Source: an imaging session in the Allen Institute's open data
# Somatostatin cells in V1 signal motion against front-to-back flow

When a mouse runs forward, the world slides across each eye from front to back. Anything that moves against that stream is probably moving by itself. In the primary visual cortex (V1) of this mouse, somatostatin-expressing (Sst) inhibitory neurons responded powerfully to that situation. A small patch of dots moving against a front-to-back background drove them about eight times more strongly than the same conflict on a background moving forward, up or down. Every cell with this response preferred the same background, and the mouse did not have to be running.

Sst cells in two higher visual areas also favoured disagreement. They responded more to dots that shared no common direction than to dots moving together. In both places, uniformly moving dots recruited little Sst activity.

## The cells and the experiment

Sst cells collect excitation from many nearby pyramidal neurons and return inhibition, largely to their dendrites. They are themselves inhibited by interneurons that express vasoactive intestinal peptide (VIP). In the classic account they add up activity over a wide region and suppress responses to large stimuli. Later work found that Sst cells centred on a stimulus can prefer modest sizes, and that running strengthens their responses to large stimuli (Dipoppa et al., 2018).

This session, from the Allen Institute's OpenScope programme, followed 160 Sst cells in a four-month-old male mouse for 69 minutes, using the calcium indicator GCaMP6f. There were 25 cells in V1, 39 in the anterolateral area (AL), 55 in the anteromedial area (AM) and 41 in the rostrolateral area (RL). Each area was imaged near 155 µm and near 280 µm below the surface. Cells that appeared at both depths count once.

The mouse had no task and was free to run on a disc. After receptive-field mapping, full-screen gratings and short blank periods, it saw 2,024 one-second displays of bright dots on black, half a second apart. The dots filled the screen, or filled only a small central patch, or moved one way in the patch and another way around it. Coherence, the share of dots moving together, was 100%, 60% or zero. The mouse ran on 46% of these trials, typically at 17 cm/s, and its running had no effect on the display.

A response below is the percentage rise in fluorescence above the level just before the stimulus, averaged over all cells of an area unless stated otherwise. In the higher areas, stray screen light adds about one percentage point. Error bars and bands show standard errors across trials. The labels front and back rest on the Institute's usual screen convention.

## V1 cells detect conflict mainly on one background

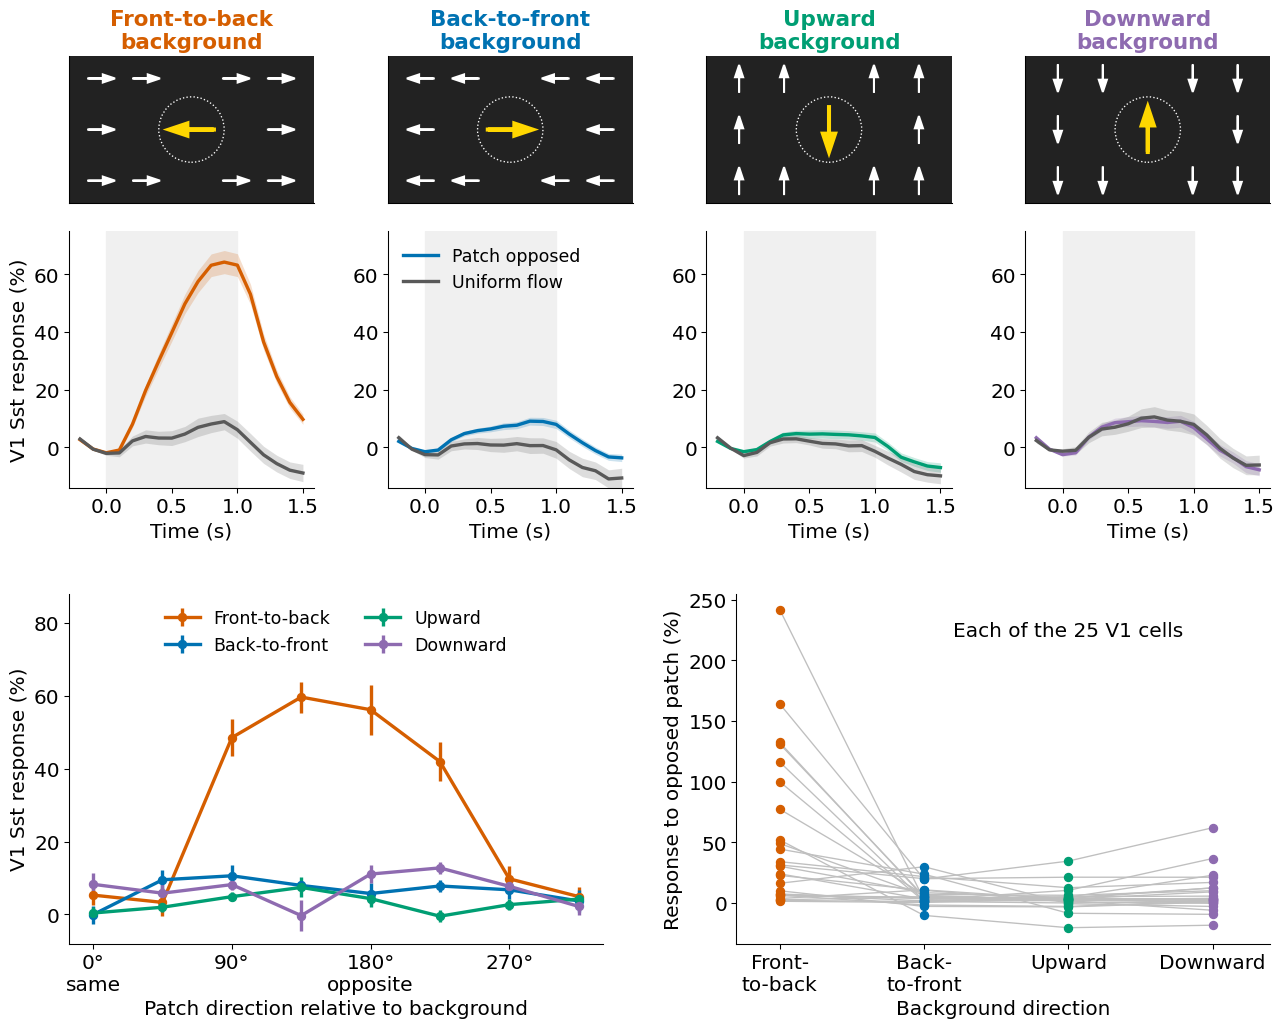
A patch moving within 45° of directly against a coherent front-to-back background raised V1 Sst fluorescence by 53%. An equally opposed patch gave 7% on a back-to-front background, 4% on an upward one and 8% on a downward one. Front-to-back flow with no conflicting patch gave 5%. The conflict response emerged about 0.2 seconds after the dots appeared and built up through most of the second.

Sixteen of the 25 V1 cells responded reliably more when the patch opposed front-to-back flow than when it went along with it. About five also registered conflict on upward or downward backgrounds, at most a quarter as strongly. The cells were selective about the background but tolerant about the patch, which could move anywhere from straight up, through forward, to obliquely forward and down. A straight downward patch was a curious exception, giving 10% against 48% for an upward one. The response was larger in the 16 deeper cells (70%) than in the 9 superficial ones (21%), as was the response to the patch alone.

In the stationary mouse the combination did far more than its parts. The patch alone gave 6%, the background alone 5%, and the two together 44%. During running the patch alone was already effective, and the combination gave little more than the sum. Lowering the coherence of both to 60% cut the overall response from 53% to 17%.

The ordinary explanations fail. The same four combinations, out of 56, came top in each half of the session. Without the five strongest cells, the front-to-back background still beat the others by 26% to 4%. The surrounding tissue brightened only a third as much as the cell bodies. The four backgrounds were equally bright, and the effective displays caused no distinctive change in pupil size or running.

Sensitivity to opposed motion is known in the mouse superior colliculus. There, however, an opposed surround boosts excitatory cells, while any surround suppresses inhibitory cells (Barchini et al., 2018). The early visual system is also known to favour front-to-back motion. Retinal cells tuned to it are over-represented and pass their bias to the upper layers of V1 (Rasmussen et al., 2020), and V1 VIP cells respond almost exclusively to faint gratings drifting in or near that direction (Millman et al., 2020).

My guess is that this front-to-back channel facilitates excitatory neurons that see a different motion, and that Sst cells report their pooled activity. Mere relief from surround suppression could explain the response during running, but not at rest, when the background raised it far above that to the lone patch. The comparison could take place in cortex or arrive ready-made from the retina or thalamus. It needs no motor signal, since it worked in a stationary animal.

## Running passes the response from one cell to another

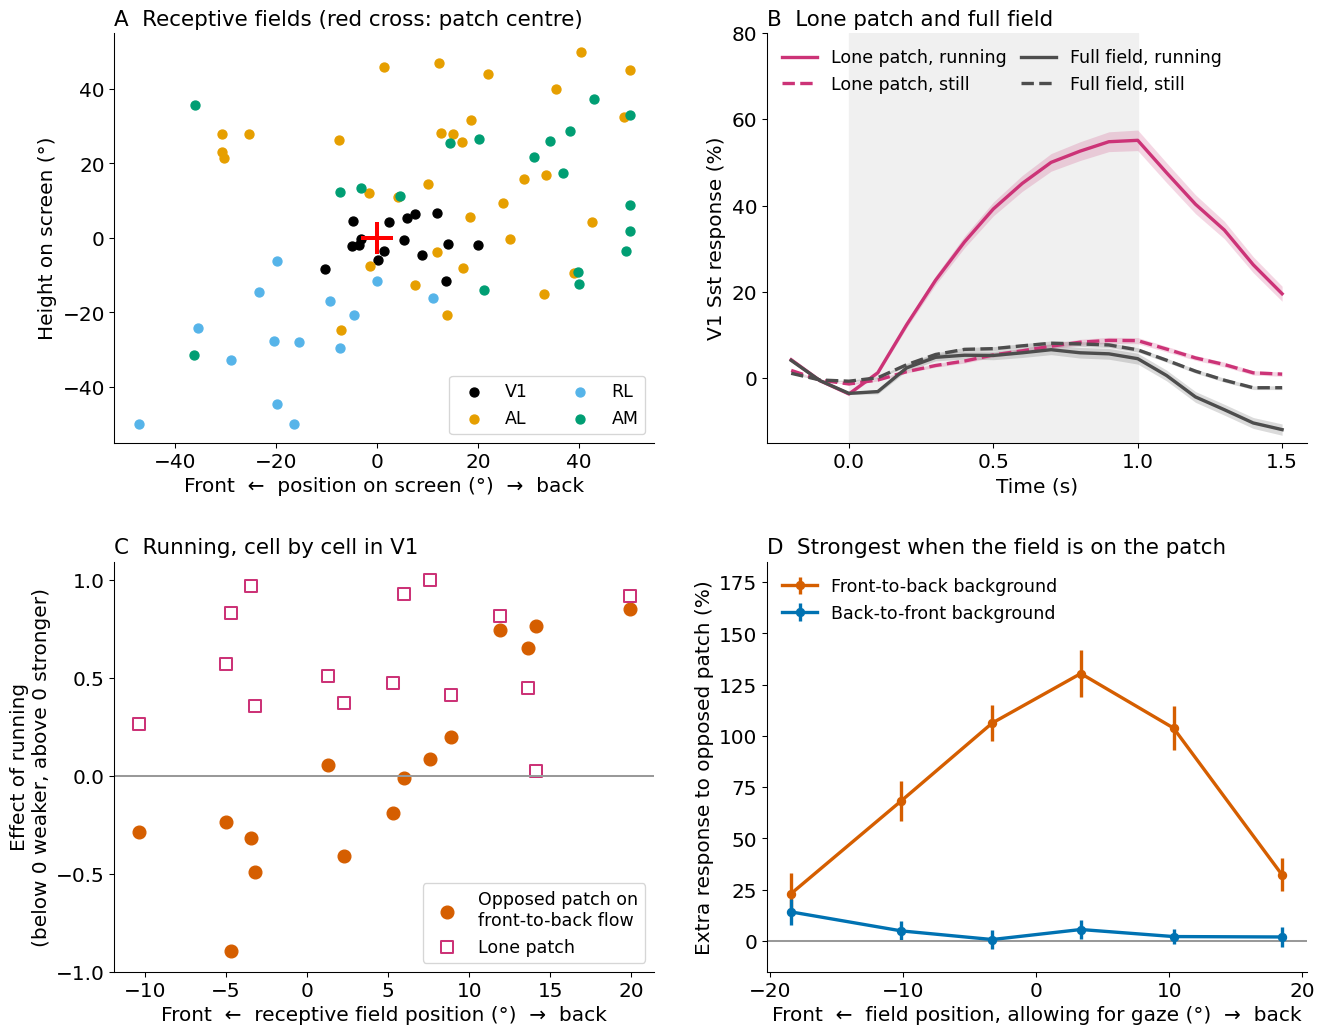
The V1 cells were well placed to see the patch (panel A). Fourteen of the 16 with a measurable receptive field had it within 15° of the patch's centre, against 9 of 66 in the higher areas. None of the 135 higher-area cells showed the enhanced conflict response, and eight were suppressed. Because so few of them looked at the patch, this does not show that the response is unique to V1.

Running changed the V1 population's conflict response only moderately, from 44% to 61%. Individual cells changed far more, and in both directions. Of the 16 responsive cells, five grew reliably stronger and five weaker. One rose from 19% to 233%, while another fell from 162% to 68%. They could easily be mistaken for two Sst subtypes with opposite responses to locomotion.

The main cause appears to be the eye. When this mouse ran, its gaze swung forward by about 12°, carrying every receptive field with it. Fields that lay behind the most effective spot at rest moved onto it, and fields already on it slid past. A cell's field position predicted the effect of running with a rank correlation of 0.87 across 15 cells (panel C). In most of them, eye position predicted responses on held-out trials better than running did. With gaze taken into account, the cells trace out a single peak, roughly 25° wide (panel D). Running changed which Sst cells carried the signal more than it changed the total.

That peak lies near the patch's nominal centre. However, the lone patch worked best with fields at least 10° further forward, so the peak may really lie at the patch's rear edge. There, a backward-moving background and a forward-moving patch stream apart. Cells that simply like such local expansion should respond equally to the mirror-image display when their fields lie on the front edge. The mirror image evoked an extra 14% at the most forward positions, about a tenth of the 130% peak for front-to-back flow. The cells may therefore signal a motion border, but they seem to favour one arrangement of it, although only about five fields reached far enough forward to test this.

## A lone patch drives V1 cells mainly during running

The lone patch behaved differently (panel B). It evoked 7% at rest and 47% during running. Running strengthened this response in 21 of the 25 V1 cells and weakened it in none, and the effect was unrelated to where their fields lay. About half of the increase went with the forward gaze. Yet on trials with similar eye positions, running still nearly tripled the response, from 9% to 26%. The direction of the lone patch hardly mattered, with only one cell reliably tuned to it.

Filling the screen with dots removed most of this response. Full-field dots gave 7% at rest and 5% during running, and the running animal's Sst cells fired about six times more to the patch than to the full field, as inferred from their calcium signals. These cells, often cast as the source of surround suppression, were strongly subject to it, but only with dots. Full-screen gratings excited 21 of the 25, and during one brief run drove them as strongly as the lone patch.

Across all four areas, running during the dots raised mean fluorescence by more than five percentage points in 54 cells and lowered it that much in five. During the single half-minute run in front of a black screen, V1 Sst cells showed no average increase, although AL and AM cells rose by 3% and 5%. The V1 pattern agrees with earlier evidence that running mainly amplifies the visual drive to Sst cells (Pakan et al., 2016). A possible explanation is that a small patch excites local pyramidal cells strongly, running amplifies them, and a uniform surround of dots silences them before they can recruit Sst cells. The lone patch also sat on a much darker screen, so size and light level are not fully separated.

## AL and AM cells prefer incoherent motion

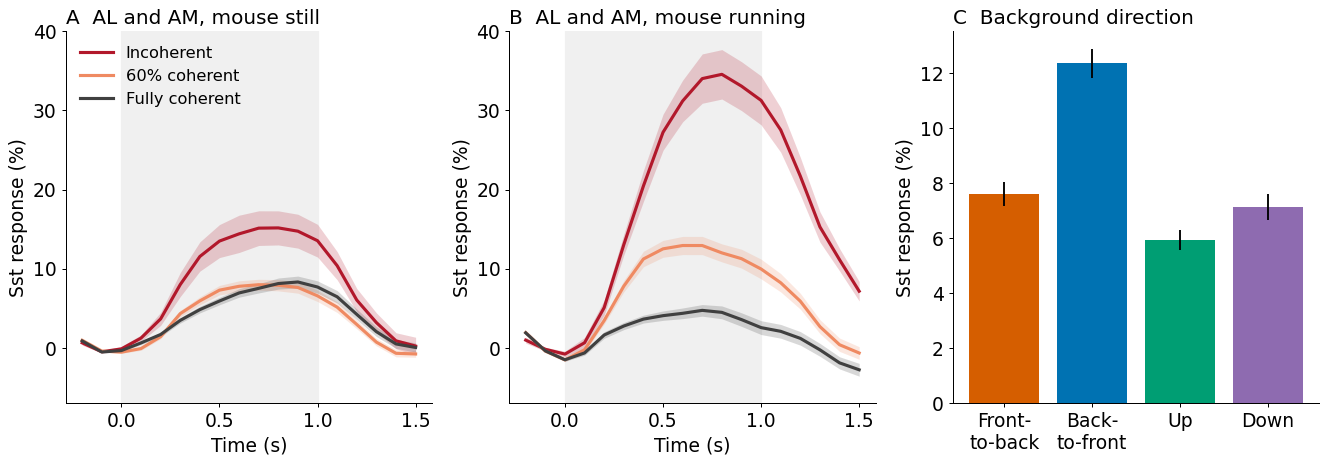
Excitatory populations in AL and AM are among the most responsive to coherent motion in the mouse cortex, especially in the lower visual field (Sit and Goard, 2020). The Sst cells here, whose mapped fields lay mostly in the upper half of the screen, leaned the other way. Responses to full-field dots grew as coherence fell in 21 of 39 AL cells and 27 of 55 AM cells. The same held for 10 of 25 cells in V1 and 6 of 41 in RL. Only eight cells in the whole recording preferred coherence. Of the 54 higher-area cells that favoured incoherence, 51 leaned the same way on the separate trials that contained a patch. RL contributed little because dots barely drove it, although gratings excited 33 of its cells.

Running widened the preference (panels A and B). At rest, AL and AM cells responded with 14% to incoherent dots and 7% to either partly or fully coherent dots. During running, the three responses spread out to 30%, 11% and 4%. Inferred firing rose 2.5-fold for incoherent dots and did not change for coherent dots. The apparent fall in the coherent response therefore mostly reflects a higher starting level. Running amplified the response to disorder and left the response to uniform flow where it was.

The displays were similarly bright at every coherence, and the preference during running persisted across eye positions. In the stationary mouse, a wide pupil brought only a small, unreliable shift in the same direction, so it remains open whether locomotion or general arousal is the cause.

Pooling offers a simple mechanism. Incoherent dots stimulate excitatory cells of every preferred direction, whereas coherent dots stimulate one group and engage its same-direction surround suppression. An Sst cell summing across directions would then receive most input from incoherent motion. If so, dendritic inhibition would be strongest when motion evidence is mixed and would lift when a clear direction emerges. That is a guess, because no excitatory cells were recorded, and the stray dots, whose paths are unknown, may also have added flicker.

## AL and AM cells favour the reverse of the flow that running produces

Broad pooling did not erase direction tuning in these areas (panel C). A back-to-front background evoked 12%, against 6% to 8% for the other three directions. Of the 36 AL and AM cells that were tuned for the direction of full-field dots, 20 preferred exactly back-to-front among the eight directions shown, where an even spread would give four or five. The bias was present both at rest and during running.

This echoes V1, where the effective patch moved roughly the same way. One possibility is that VIP cells tuned to front-to-back motion hold Sst cells down during ordinary flow. But in V1 those cells prefer faint stimuli, and they would not explain why upward and downward motion were just as weak, so extra excitation from back-to-front motion is the simpler account. The pupil also constricted slightly less for this direction, which leaves room for a contribution from arousal.

## The last few seconds leave two traces

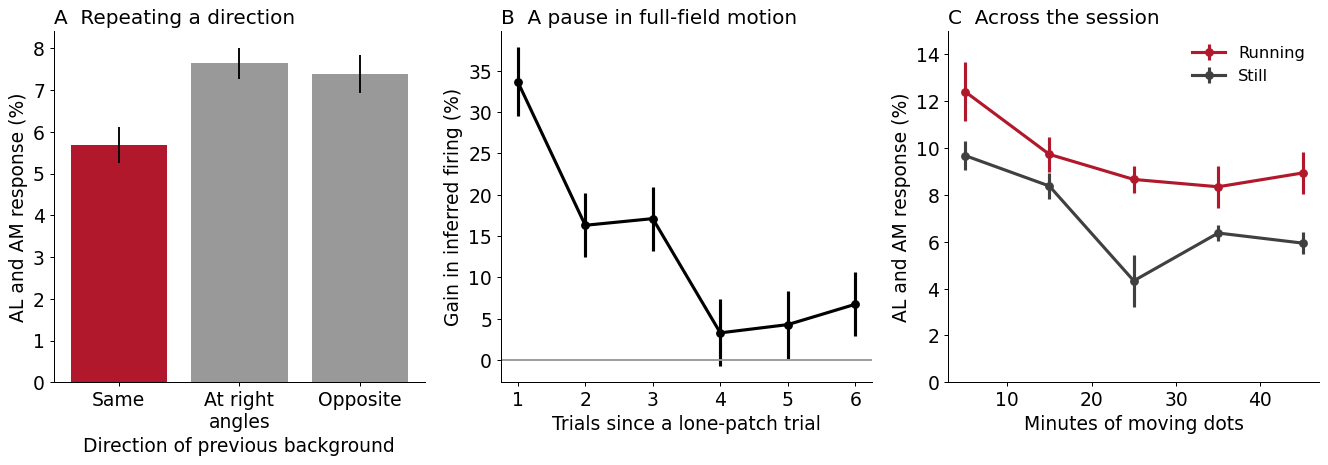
One trace was specific to direction and brief (panel A). When a background repeated the direction of the previous one, AL and AM cells responded with 5.7% instead of 7.5%, a loss of a quarter. The change had this sign in 78 of the 94 cells. A preceding opposite direction acted no differently from a perpendicular one, and the effect was undetectable two trials later. V1 cells showed no such loss in their average response. Adaptation this selective suggests that the fatigue lies in direction-tuned inputs or their synapses. Fatigue of the Sst cell itself should weaken every direction alike.

The other trace was more general and lasted longer (panel B). A lone-patch trial gave most AL and AM cells a two-second rest from motion in their receptive fields. Their inferred firing was 34% higher on the next full-field trial, about 16% higher on each of the two after that, and back to normal by the fourth. The dark pause also doubled the pupil's area, which could explain some of the first increase. By the second and third trials, however, the pupil was within 8% of its usual area. These circuits thus carry about five seconds of stimulus history, probably as recovery from adaptation somewhere between the retina and the cortex.

## Responses fade over the hour but keep their preferences

Between the first and last ten minutes of dots, AL and AM responses fell from 9.7% to 5.9% at rest and from 12.4% to 8.9% during running (panel C). At rest, 42 of the 94 cells declined reliably and three grew. Most of the loss came in the first half hour. The V1 conflict response was already large on its first presentation, at 68%, so it was not learned during the session. It averaged 66% in the first half and 40% in the second, with the same preferred combinations.

Drowsiness is an unlikely cause, since the decline also occurred during running and the resting pupil was wider at the end. The cell bodies dimmed by about a tenth at most, which argues against heavy bleaching or loss of focus. Slow adaptation of the excitatory input is plausible. However, the image of the eye became irregular in the last 22 minutes, so a change in the eye itself may account for some of the late loss.

## What this session suggests

In this mouse, Sst responses to dots depended more on how their motion was organised than on how much of the screen was moving. Uniformly moving dots recruited little, unlike drifting gratings. Incoherent motion recruited Sst cells in AL and AM, and a local violation of front-to-back flow recruited them powerfully in V1.

It is tempting to see a circuit built around the flow of forward locomotion, which stays quiet for that flow and reacts to things moving independently within it. The inhibition might sharpen the outline of such an object, or simply keep a strong excitatory response in check. Both ideas are conjecture. The central result rests on 16 neighbouring cells, one dot speed and one part of the visual field in one animal. A direct test would move the patch to places where forward running produces a different direction of flow, and ask whether the preferred background turns with it.

